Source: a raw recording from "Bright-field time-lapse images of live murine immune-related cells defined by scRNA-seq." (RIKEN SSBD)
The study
Single live mouse cells were filmed, then isolated by an automated cell picker and profiled by single-cell RNA sequencing, which gave each cell its type. One set covers three cell lines (T cell, leukemia, hematopoietic progenitor), the other primary blood CD4+ T, CD8+ T and B cells.

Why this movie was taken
It is one of many recordings pairing a cell's appearance with its sequenced type; it was not chosen for any event. This cell was typed as hematopoietic progenitor line; the three lines were apparently imaged as a mixture (inferred from the file name). Greyscale bright field, one focal plane, Nikon Ti2-E, 20x; no reporter, and brightness depends on optics and focus. 30 frames, 1 min apart, 0 to 29 min. The field is 32 x 32 µm, enlarged 4x to 0.08 µm per pixel (original 0.32), with fixed contrast and no frames dropped or averaged. The crop appears re-centred on the cell, so travel cannot be read and surroundings may shift. Any other cell in view is of unknown type. No treatment or control is recorded; medium, temperature and substrate are unknown.

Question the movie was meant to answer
No specific one is stated; what, if anything, changes in the cell's outline, size, internal texture or surroundings over 29 min?

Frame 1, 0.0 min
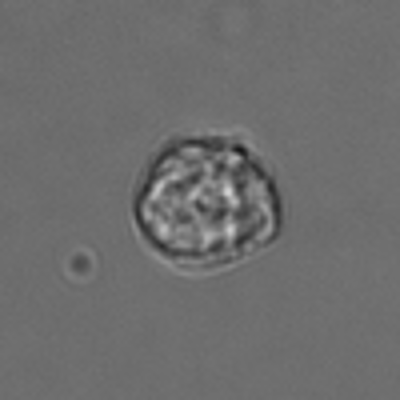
This cell, typed by its transcriptome as a hematopoietic progenitor line, is alone in the field and looks intact and loosely rounded, about 11-12 µm by 10 µm. Progenitors of this kind usually grow in suspension or weakly attached. An actomyosin cortex under the membrane holds them near-round, and local changes in cortical tension or actin assembly can push out ruffles, blebs or a leading edge within a minute or so. Inside, a large nucleus normally leaves limited room for mitochondria, vesicles and granules.

The cell's outline is continuous but slightly angular, which suggests a cortex under uneven tension rather than a fully relaxed sphere. A thin, pale lip extends beyond the dark rim on the side nearer the small particle, probably a shallow ruffle or flattened margin, although defocus of a curved edge could add to it. A compact dark knob on the opposite margin may be a small surface fold or protrusion. The interior is coarsely mottled, consistent with crowded organelles over the nucleus, but without a label I cannot separate them or place the nuclear border. I see no cleavage furrow or large blebs, so neither cytokinesis nor overt death is evident. The small round body outside could be a vesicle or debris.

With no treatment recorded, the film tests whether this cell's edge and contents remodel spontaneously over 29 min.

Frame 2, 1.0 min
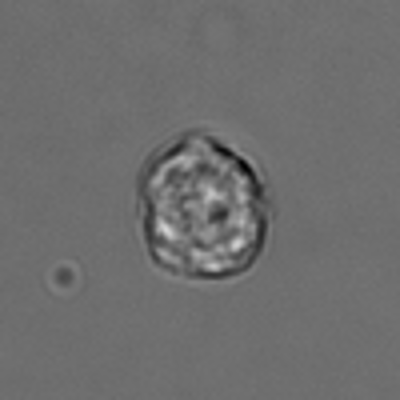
The progenitor has changed its whole outline within a minute, probably because its cortex is being remodelled, although nothing here labels the cortex. It was broader than tall at about 11.5 by 10 µm and is now about 10 by 11.5 µm, tapering to a blunt tip on the side away from the former lip. With the projected area roughly unchanged, this looks like redistribution of contents rather than swelling or shrinkage. Perhaps actomyosin contracted along the flanks while the tip, where the dark rim is interrupted, yielded or was pushed out by actin. A loosely attached cell tumbling over could also swap the axes and bring a tip that already existed into profile.

The pale lip has gone, so that margin was probably a transient ruffle that has been withdrawn. Both flanks show a slight notch, too shallow to call a cleavage furrow. The interior mottling is rearranged, consistent with organelles being carried along, though a focus change could contribute.

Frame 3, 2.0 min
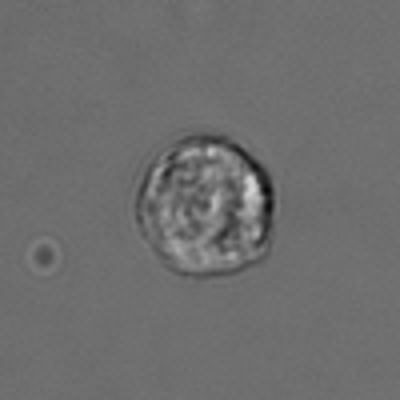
The progenitor has rounded up again, so the pointed shape lasted no more than about two minutes and did not become a stable front. The blunt tip has been drawn back and both flank notches have smoothed out, leaving a nearly circular outline of about 11 by 11.5 µm. That rules against the notches being an early cleavage furrow, which would be expected to deepen. Probably cortical actomyosin tension evened out around the cell and pulled the tip in, although rolling could also have turned it out of profile.

The edge is not fully quiet: on the flank away from the particle, a thin pale margin now lies outside the end of the dark rim, perhaps a new small ruffle. The footprint looks slightly larger, but rounding or slight flattening could explain this without a volume change. The internal mottling has rearranged again, too much to follow individual organelles at one-minute spacing.

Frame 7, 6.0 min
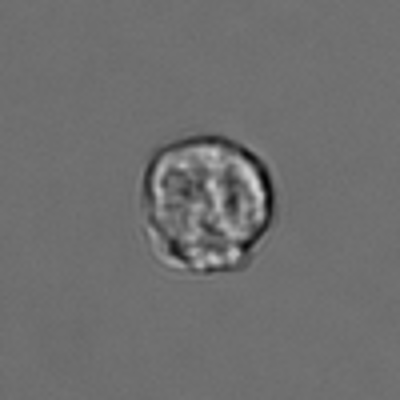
The progenitor moves from ruffling around its edge to concentrating its activity at one pole, so its cortex may have broken symmetry. At 3 min, folds and pale lips crumple several sides at once. By 4 min the cell is drawn out to about 11 by 13 µm, with a smooth dome at one end and a lumpy opposite end bearing a small knob. It nearly rounds up by 5 min, then at 6 min shows a compact body of about 10 by 11 µm, with a narrower granular cap and a pale lip on that same irregular side.

Probably actomyosin tension holds the dome smooth while a weaker or actin-rich cortex at the other pole ruffles or bulges. Without readable travel, I cannot tell a leading edge from a trailing uropod. The dark shoulders beside the cap could mark local constriction, but the cap is too small and one-sided to suggest ordinary cytokinesis. The smaller footprint may reflect rounding or focus rather than volume loss. The neighbouring particle has left view, which in a re-centred crop is not evidence of uptake.

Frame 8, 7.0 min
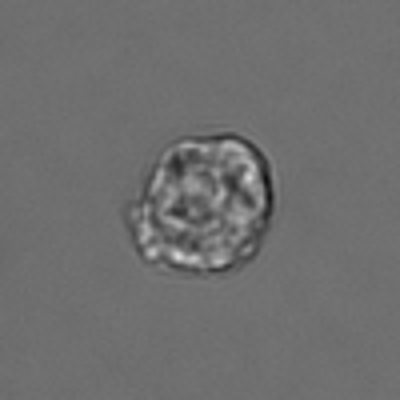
The progenitor keeps its activity at the same pole, but that pole has broadened instead of pinching off. The dark shoulders beside the granular cap are gone and the cap has merged with the body, which argues further against a division furrow. Where the thin pale lip lay at 6 min, a lumpy lobe with bright spots now projects about 1 to 1.5 µm, widening the cell from about 10 to 11.5 µm while its length stays near 11 µm. Probably actin assembly thickened that ruffle into folds, or cytoplasm flowed into it as local constriction relaxed; several small blebs could look similar. A small fold or bulge also marks the other corner of this pole.

The opposite dome is no longer evenly taut: it has a shallow dent, and much of its dark rim has thinned, consistent with lower cortical tension or slight flattening, though focus may contribute. A rounded central area in the rearranged interior might be the nucleus, but its border is unclear.

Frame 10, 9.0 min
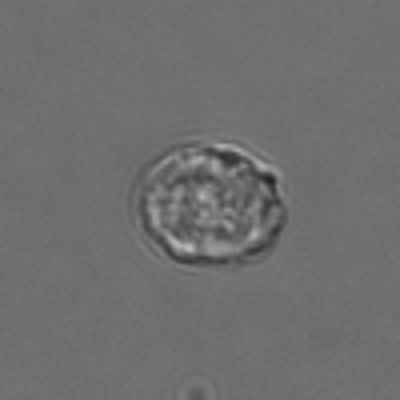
The progenitor has not kept its active pole, which weakens my 6 min suggestion that its cortex had settled into a polarity. By 8 min the lumpy lobe is gone and that side is smooth, leaving an almost round cell of about 10.5 by 11.5 µm, so the lobe was withdrawn or flattened within about a minute. By 9 min the cell is an oval of about 11.5 by 10 µm, and the former dome side carries a pale lip, dark folds and a small bulge.

Probably contraction and membrane recoil absorbed the old lobe while new actin assembly ruffled the other side. A loosely attached cell turning over could also bring the same active patch round, and the frames cannot separate these.

The coarse bright and dark patches of 8 min give way to a finer central texture within a paler border, perhaps the nucleus, though a focus shift could do this. A small particle is again nearby; if it is the same one, it was not engulfed.

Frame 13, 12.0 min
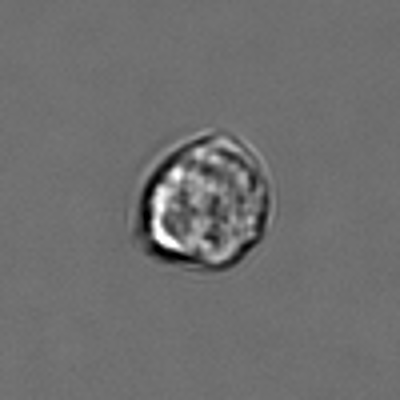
The progenitor keeps relocating its cortical activity, which supports a restless edge without a lasting front. By 10 min it is almost round, about 11 µm across, with the old folds reduced to a small side bulge. At 11 min a thin flap extends from the opposite margin, while the formerly ruffled side is dented. By 12 min the flap is no longer distinct; the cell is about 10 by 11 µm, with a blunt peak at one end and a corner on the former flap side.

Probably the flap was an actin-rich ruffle that folded back or was withdrawn, while uneven actomyosin tension straightened the flanks between the peak and corner. Rolling could again contribute. The intense bright-dark edge there could mean a thicker, steeper margin, but tilt or focus could produce it too, so I would not infer denser cortex or condensing contents. No sustained furrow or large blebs appear, giving no sign of cytokinesis or overt death.

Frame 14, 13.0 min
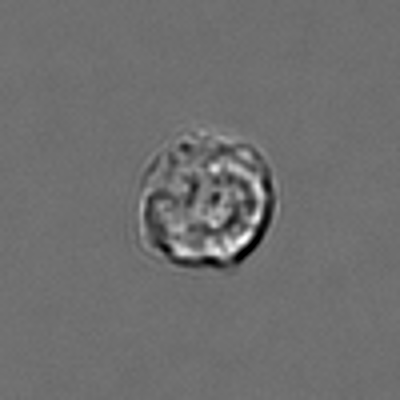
The progenitor gives up its peaked shape within a minute and rounds to about 10.5 by 11.5 µm, while its frilled, active edge shifts to the end that carried the peak. The peak is replaced by a low, uneven margin with a broken rim and small dark and bright spots, probably fine actin ruffles or folds seen partly face-on; tiny blebs could look alike. The former corner side has relaxed into a thin pale margin, consistent with lower cortical tension or local spreading.

The steep bright-dark edge now lies on the opposite flank. Such a quick swap favours tilt, rolling or a shift in where the cell is thickest over a lasting local thickening of cortex, and supports the caution at 12 min. Curved bands inside that flank could be membrane folds or the border of an off-centre nucleus, but I cannot tell which. A shallow dent nearby is one-sided, so it does not suggest a cleavage furrow.

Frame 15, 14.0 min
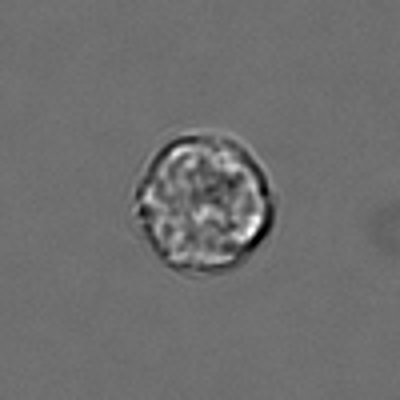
The progenitor smooths its frilled end within a minute and rounds to about 11 µm across, so that patch of activity was again short-lived. A nearly continuous dark rim now replaces the broken, spotted margin there, probably because the fine ruffles were withdrawn or folded flat as cortical tension evened out; rolling or a focus shift could also hide them. The shallow dent has flattened out, which further weakens any reading of it as an early furrow.

The edge is not wholly quiet. On the flank that had the thin pale margin, the rim is now interrupted by a small dark knob and notch, perhaps a local fold or tiny protrusion where the lip was drawn in.

The steep bright-dark edge stays on the same flank but is shorter. The curved bands inside it have given way to scattered mottling, which fits transient folds or a changed orientation better than a fixed nuclear border. I see no evidence of swelling or large blebs.

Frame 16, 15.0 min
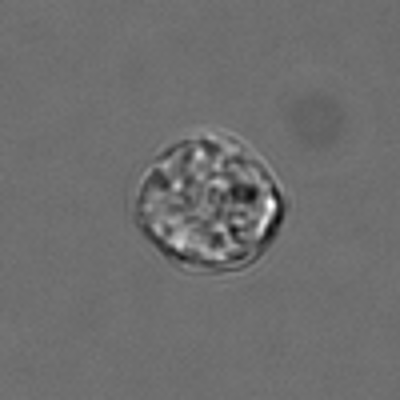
The progenitor relaxes from its near-round shape into a broader, angular one, about 12 by 11 µm, as its irregular edge moves again. A pale, thin margin now lies outside a faint rim along the flank between the former frilled end and the steep edge, probably a new low ruffle or local spreading where cortical tension fell. Near the steep edge, a doubled contour on the other side could be another thin lip or fold. The knob and notch have gone, so they were short-lived too. The slightly greater length fits flattening or these margins without a volume change, because the projected area has hardly altered.

The steep edge has now stayed on roughly the same flank for three frames, now at a blunt corner, so that side may be thicker or more curved for longer than I suggested at 13 min.

Inside, a compact dark patch of about 2 by 1.5 µm has appeared near that side. It could be clustered granules, a vacuole or a surface fold brought into focus; one frame cannot decide. The blurred round object nearby, about 4-5 µm across, is much larger and fainter than the small particle seen earlier, so it is either a different body or one far out of focus. It does not touch the cell in this view.

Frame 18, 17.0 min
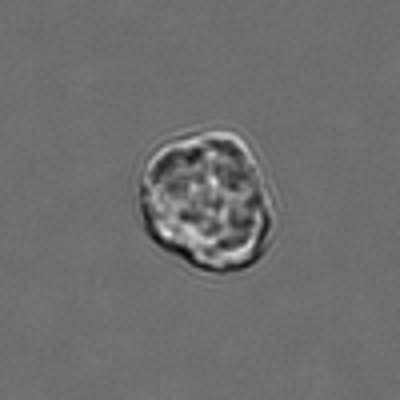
The progenitor first smooths out and then becomes lumpy again, so its regular outlines remain brief pauses. By 16 min the angular corner has relaxed into a smooth oval of about 11.5 by 10 µm, with only a shallow dent on one long side. By 17 min it is lumpy and about 10 by 11.5 µm, with a dent beside a blunt lobe and shallow hollows on other flanks. Probably uneven actomyosin contraction drew the flanks inward while cytoplasm filled the lobe where the cortex yielded; tumbling could also swap the long axis. The hollows are shallow and unevenly spaced, so they do not yet suggest a cleavage furrow.

The steep edge seen at 15 min has already given way to a thinner rim at 16 min, so my suggestion of a longer-lived thick side now looks weak. At 17 min the rim is split: nearly half of it, around the end opposite the lobe, carries a bright outer line, while the dented side and lobe keep a dark rim with a broad pale inner border. That split suits a tilted cell or uneven height better than a difference in cortex. The compact dark patch is also no longer distinct, favouring a transient fold or focus effect over a stable vacuole.

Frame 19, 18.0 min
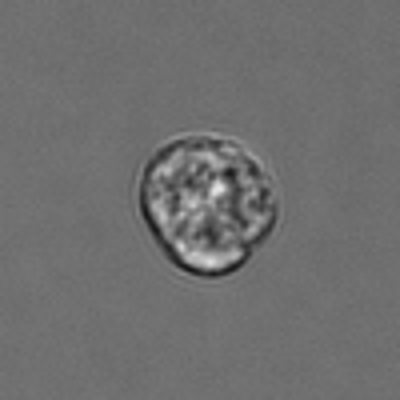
The progenitor rounds most of its body again but keeps one bulge. Its outline is now about 11 by 11.5 µm, and the deep dent beside the blunt lobe has flattened into an almost straight flank. The lobe remains as a smooth cap about 6 µm wide, now set off on its other side by a small, sharp notch. A pale, finely textured crescent about 1.5-2 µm deep fills the cap, with the coarser mottling lying behind it. Probably cytoplasm was pressed into a weakly supported patch of cortex faster than organelles could follow, as in a broad, shallow bleb; a fold or a lensing effect at the curved margin could look similar. The notch has no partner across the cell, so it does not suggest a cleavage furrow.

The flank beyond the notch has a broken, spotted rim, consistent with fine ruffles. A dark curved band inside it may be a fold or part of the nuclear border. The broad pale inner border of 17 min has gone, which supports tilt or focus as its cause.

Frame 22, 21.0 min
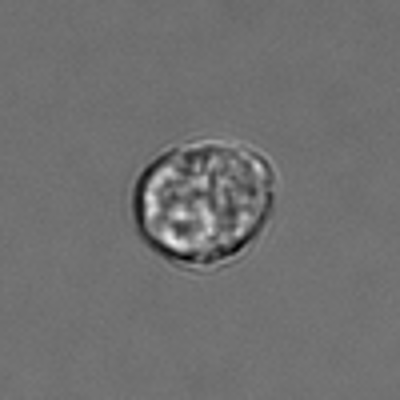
The progenitor pushes out a local bulge, loses it again and returns to a smooth outline, so it still makes no lasting front. By 19 min the cap has blended into a blunt, tapered end and its pale crescent is broken up, consistent with organelles mixing into a transient bleb, though reorientation could also do this. A knob about 3 µm wide and 1.5 µm high now protrudes at the opposite end, and a notch indents one flank.

By 20 min the knob is gone and the former cap end is lumpy with small bright bumps. The knob's brief life fits a small bleb, which in other cells expands for 10-30 s and is drawn back over 1-2 min [PMC4632591], but a folded ruffle or tumbling remains possible. The bumps look more like fine ruffles. The flank that carried the notch has lost its dark rim and shows weak contrast, so it may have flattened or spread, or lie out of focus.

At 21 min the cell is a smooth oval of about 11 by 10 µm, with a spotted patch left at the lumpy end. Probably actomyosin tension drew the folds in. The slightly smaller footprint fits rounding in height without volume loss, and no paired furrow formed.

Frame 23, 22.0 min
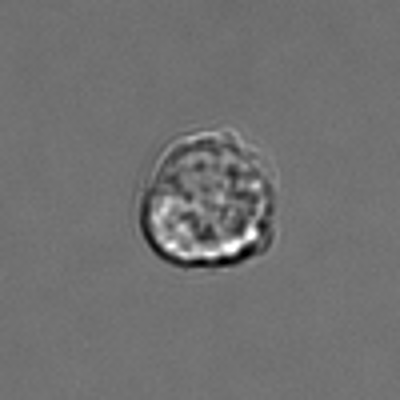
The progenitor ends its smooth pause within a minute and becomes irregular at several places, so the even outline of 21 min was again brief. It changes from an oval of about 11 by 10 µm to a rounded body of about 10.5 by 11 µm. A thin pale margin now spreads along a broad arc on one side, with a small peaked fold at its end. A separate flap about 1 µm high sits at the corner beside the opposite side. Probably actin pushed out a low ruffle along the arc where cortical tension fell, while the flap is a smaller ruffle or a tiny bleb.

The side opposite the arc has a smooth, steep bright-dark edge, and the spotted patch of 21 min is no longer distinct. Taut cortex there and a flattened margin opposite would fit, but so would tilt or rolling. This contrast between sides resembles the short-lived asymmetries before, so I would not call it polarity yet.

The finer, greyer texture toward the arc may be part of the nucleus or a thinner region, but no border is clear.

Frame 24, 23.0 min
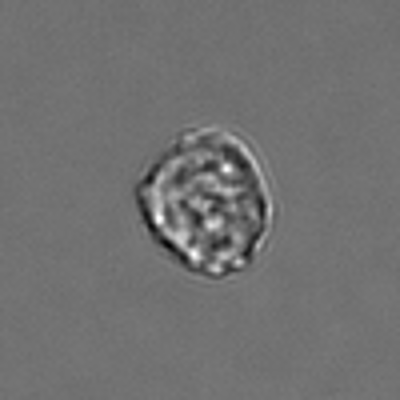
The progenitor loses its smooth, steep side within a minute and becomes angular, about 11 by 12 µm, so the side-to-side contrast of 22 min was not a stable polarity. The formerly smooth end now narrows to a blunt, scalloped tip with about three bright bumps, each roughly 1 µm wide. Beside it the flank has straightened and ends in a small pointed corner. Probably actomyosin tension pulled the flank straight between these points, while the cortex at the tip folded into fine ruffles; tiny blebs could look similar.

The thin pale margin now runs mainly along the flank that carried the flap, and the flap itself is no longer distinct. Either the old ruffle was withdrawn as a new one spread there, or the cell rolled and carried the same margin round; one-minute spacing cannot separate these. The finer, greyer texture has given way to coarse mottling throughout, which weakens it as a sign of the nucleus and fits reorientation or a focus change. No paired furrow is evident.

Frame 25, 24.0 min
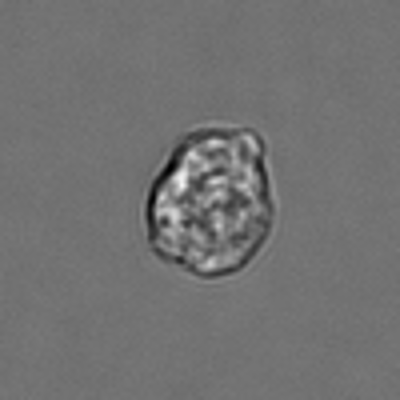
The progenitor withdraws or folds flat most of its ruffled edge within a minute and leaves one new bulge, so its cortical activity has moved again. The scalloped tip is now a smooth, blunt end with a single shallow notch beside it, and the small pointed corner has gone. The cell narrows from about 11 to 10 µm while staying about 12 µm long.

A dark rim replaces the thin pale margin on the flank that carried it. At the far end of that flank, opposite the old tip, a rounded knob about 2 µm wide now protrudes above a slightly hollowed edge. Probably flank contraction drew the ruffle in and pressed cytoplasm into a weak patch of cortex as a small bleb. The bright streak inside the knob could equally mark a folded ruffle, and rolling could bring either into profile. The notch and hollow are not paired, so they give no sign of a cleavage furrow.

A compact dark spot under 1 µm near the other flank may be a granule, vacuole or fold.

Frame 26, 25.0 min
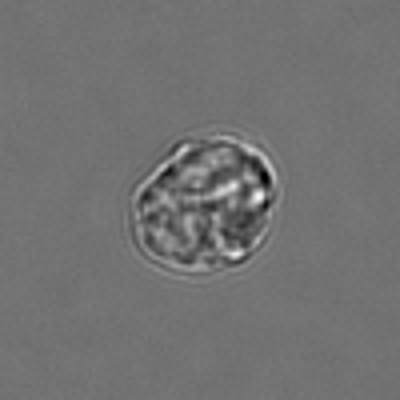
The progenitor loses its knob within a minute but stays drawn out, as a tilted oval of about 12 by 10.5 µm, so the bulge was brief while the elongation was not. The knob's corner is now a smooth arc, and the notch and hollow have gone, which again argues against a furrow. Perhaps cortical actomyosin rebuilt under the weak patch and drew it in, as in retracting blebs of other cells [PMC4632591], though tumbling could have hidden it. One flank stays straight for about 5 µm, ending in a small corner, so tension is probably still uneven.

A bright outer line replaces the dark rim around about two thirds of the cell, the largest extent so far. Such a general reversal suits a height or focus change better than ruffling everywhere, and it makes the pale margins I called ruffles at 22-23 min less certain.

A curved bright band about 4 µm long now crosses the interior, perhaps a surface fold or a nuclear border or cleft. The compact dark spot is no longer distinct, so a stable vacuole is less likely.

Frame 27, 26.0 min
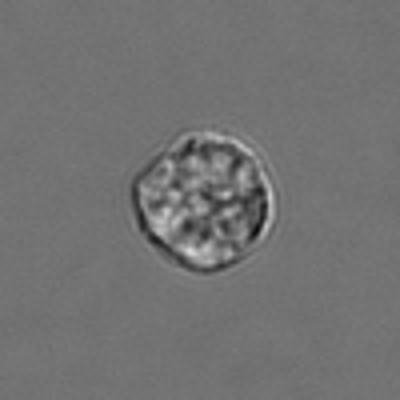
The progenitor now rounds up, from the tilted oval of 25 min to about 11.5 by 11.5 µm, so the elongation lasted about two frames before relaxing. Its outline is not even, though. The flank that was straight at 25 min is still flattened and now slightly hollowed, and the adjoining arc has straightened too, leaving a blunt corner between them. Probably actomyosin pulls both flanks taut while the cortex at the corner yields; a small roll could also bring such a corner into profile. No new bleb or flap stands out, and the hollow has no paired constriction deep enough to suggest a furrow. The interior changes about as much as in neighbouring minutes, so the cell is rounder rather than quieter.

The dark rim has returned around the corner and the adjoining end, while the opposite side keeps its bright outer line. This split suits a tilted cell or uneven height better than ruffling on one side.

The curved bright band has given way to fairly even, coarse mottling, so it was more likely a transient fold or focus effect than a fixed nuclear cleft.

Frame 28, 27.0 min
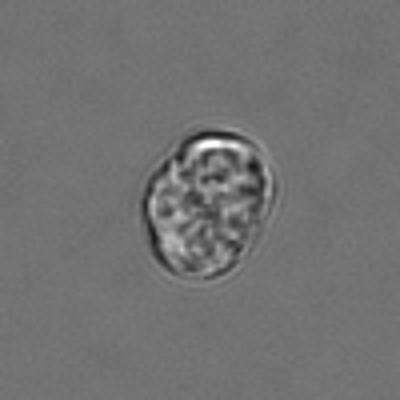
The progenitor ends its rounder minute by bulging at one end, and takes its most elongated shape of the film so far. The cell goes from near-round to a tilted oval of about 10 by 12-13 µm. A smooth, domed cap about 6 µm wide now forms the end next to the formerly hollowed flank, set off by a small, sharp notch on that side. The old blunt corner and hollow have rounded out.

Probably the flanks contracted and pressed cytoplasm under a weakly supported patch of cortex, as in a broad, shallow bleb. A bright crescent about 1 µm deep lines the cap, with mottling behind it, much like the cap at 18 min. It could be organelle-poor cytoplasm, but this edge has also flipped from a bright to a dark outer line, so tilt or a steeper margin could produce it. The notch has no clear partner, giving no sign of cytokinesis.

A thin pale margin persists on the flank beyond the cap, perhaps a low ruffle or a sloping edge.

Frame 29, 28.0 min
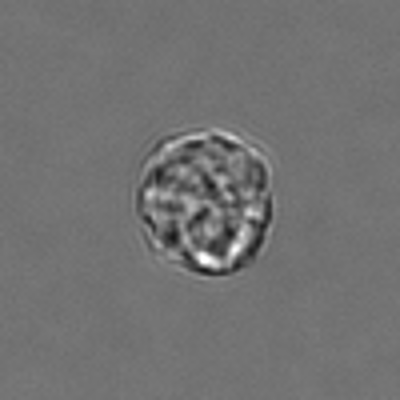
The progenitor takes its domed cap back into the body within a minute and rounds up, from a tilted oval of about 10 by 12 µm to about 11 by 11.5 µm, so this bulge was as brief as the earlier ones. The sharp notch has gone too, which again argues against a furrow. Probably cortical actomyosin rebuilt beneath the bulge and drew it in, leaving a low arc with a slight kink, though rolling could have turned the cap out of profile.

The steep bright-dark edge now lies at the opposite end, while the former cap end carries a thin bright outer line. This swap without a matching bulge suits a changed tilt, and makes organelle-poor cytoplasm a weaker explanation for the 27 min crescent.

Inside the steep end, two bright bands converge in a V around a darker, mottled area about 3-4 µm wide. They could be surface folds or part of a nuclear border, but similar bands have lasted only one frame.

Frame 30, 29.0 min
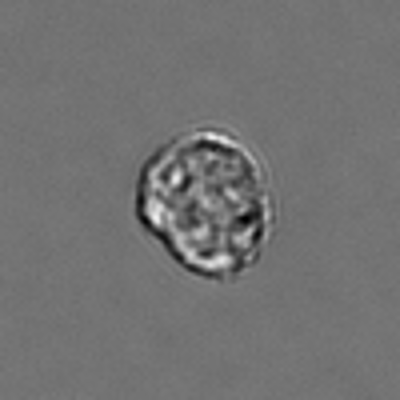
The progenitor ends the film still changing shape: the rounded outline of 28 min becomes uneven within a minute. One flank is now slightly hollowed beside a blunt shoulder, and the cell measures about 10.5 by 12 µm. Probably actomyosin drew this flank in while the shoulder yielded, though tumbling could have turned it into profile. At the far end of the hollow the rim is broken, with a small knob about 1 µm wide that could be a fine ruffle, fold or tiny bleb. The hollow is shallow, only about 0.3 µm, and has no matching constriction, so it does not suggest a furrow.

The V of bright bands has gone and a bright band now follows the hollowed flank inside its dark rim, which favours folds or edge optics over a fixed nuclear border. A compact dark patch near the opposite flank could be granules, a vacuole or a fold.

Across 29 min, the cell shows brief, shifting deformations around a fairly steady size, without a lasting front, visible division or overt death. Tumbling and tilt probably account for some of them. Simple spinning in the plane is less likely to, because the interior pattern of one minute is not found again in the next at any rotation.

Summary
A progenitor of this kind normally keeps near-round because contractile actomyosin lines its membrane, while local actin assembly or a weak cortex lets the edge ruffle or bulge. This cell probably works that way, but no marker shows it. The outline was reshaped within most one-minute intervals: tapered at 1 min and rounded at 2 min, lumpy and capped at one pole at 6-7 min, then smooth there by 8 min. Folds had appeared on another side by 9 min. Later came a flap at 11 min, a dent and lobe at 17 min, a cap at 18 min, a knob at 19 min, a scalloped tip at 23 min, another knob at 24 min and another cap at 27 min. Most were gone or altered in the next frame. The cell was close to round at 2, 5, 14 and 26 min, a smooth oval at 21 min, and clearly elongated at 24-25 and 27 min. At 29 min one flank was slightly hollowed. The cell formed no lasting front, did not divide and showed no overt death. Tumbling or tilt probably contributed.

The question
The movie answers this partly. Outline changes are clear: compare the oval with folds at 9 min, the lumpy body at 17 min, the knob at 24 min and the capped oval at 27 min. Projected size stays fairly steady, mostly 10-12 µm across and up to about 13 µm when drawn out; area varies by about 4-5% with no sustained swelling or shrinkage, although volume is not measured. Internal texture is rearranged every minute, so completely that no rotation in the plane brings one frame's pattern back in the next; organelle movement still cannot be separated from tumbling, tilt or focus. Edge contrast also reverses over parts of the rim, at 17, 23, 26 and 28-29 min and most widely at 25 min. A small particle is nearby at 0-2 min and a similar one at 9-10 min; a much larger, blurred body passes at 14-16 min. None is seen to be taken up, and re-centring prevents any conclusion about approach or travel.

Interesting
1. Brief caps and knobs (18, 19, 24, 27 min) may be blebs, which in other cells expand for 10-30 s and are retracted over 1-2 min [PMC4632591]. Confidence is moderate that they are real bulges, low that they are blebs rather than ruffles. Imaging membrane and F-actin every 1-2 s, with myosin II or Arp2/3 inhibited, would distinguish them.

2. The irregular edge keeps moving, and one pole stayed lumpy only over 6-7 min. This could mean repeated symmetry breaking that fails to stabilise, perhaps through weak adhesion or no guiding cue. Other cells of this line in the dataset also change shape throughout, and one holds a bulge of several µm for about 4 min, so longer-lived protrusions are possible in this line. Confidence is moderate for relocation, low for cause, because tumbling could carry one active patch around. A surface bead or nuclear dye would measure rotation; an adhesive substrate or CXCL12, which polarises T lymphoblasts on fibronectin [PMC2794375], would test stabilisation.

3. A shallow indentation appears on a similarly oriented flank at 17, 24 and 29 min. It is only about 0.3 µm deep or less, close to one original pixel, and hollows at least as deep occur at other orientations, so chance is the simplest reading. Confidence that it is a recurring weak, contractile or attached site is very low. Uncropped, higher-resolution imaging with myosin and adhesion markers, across many cells, would test recurrence.

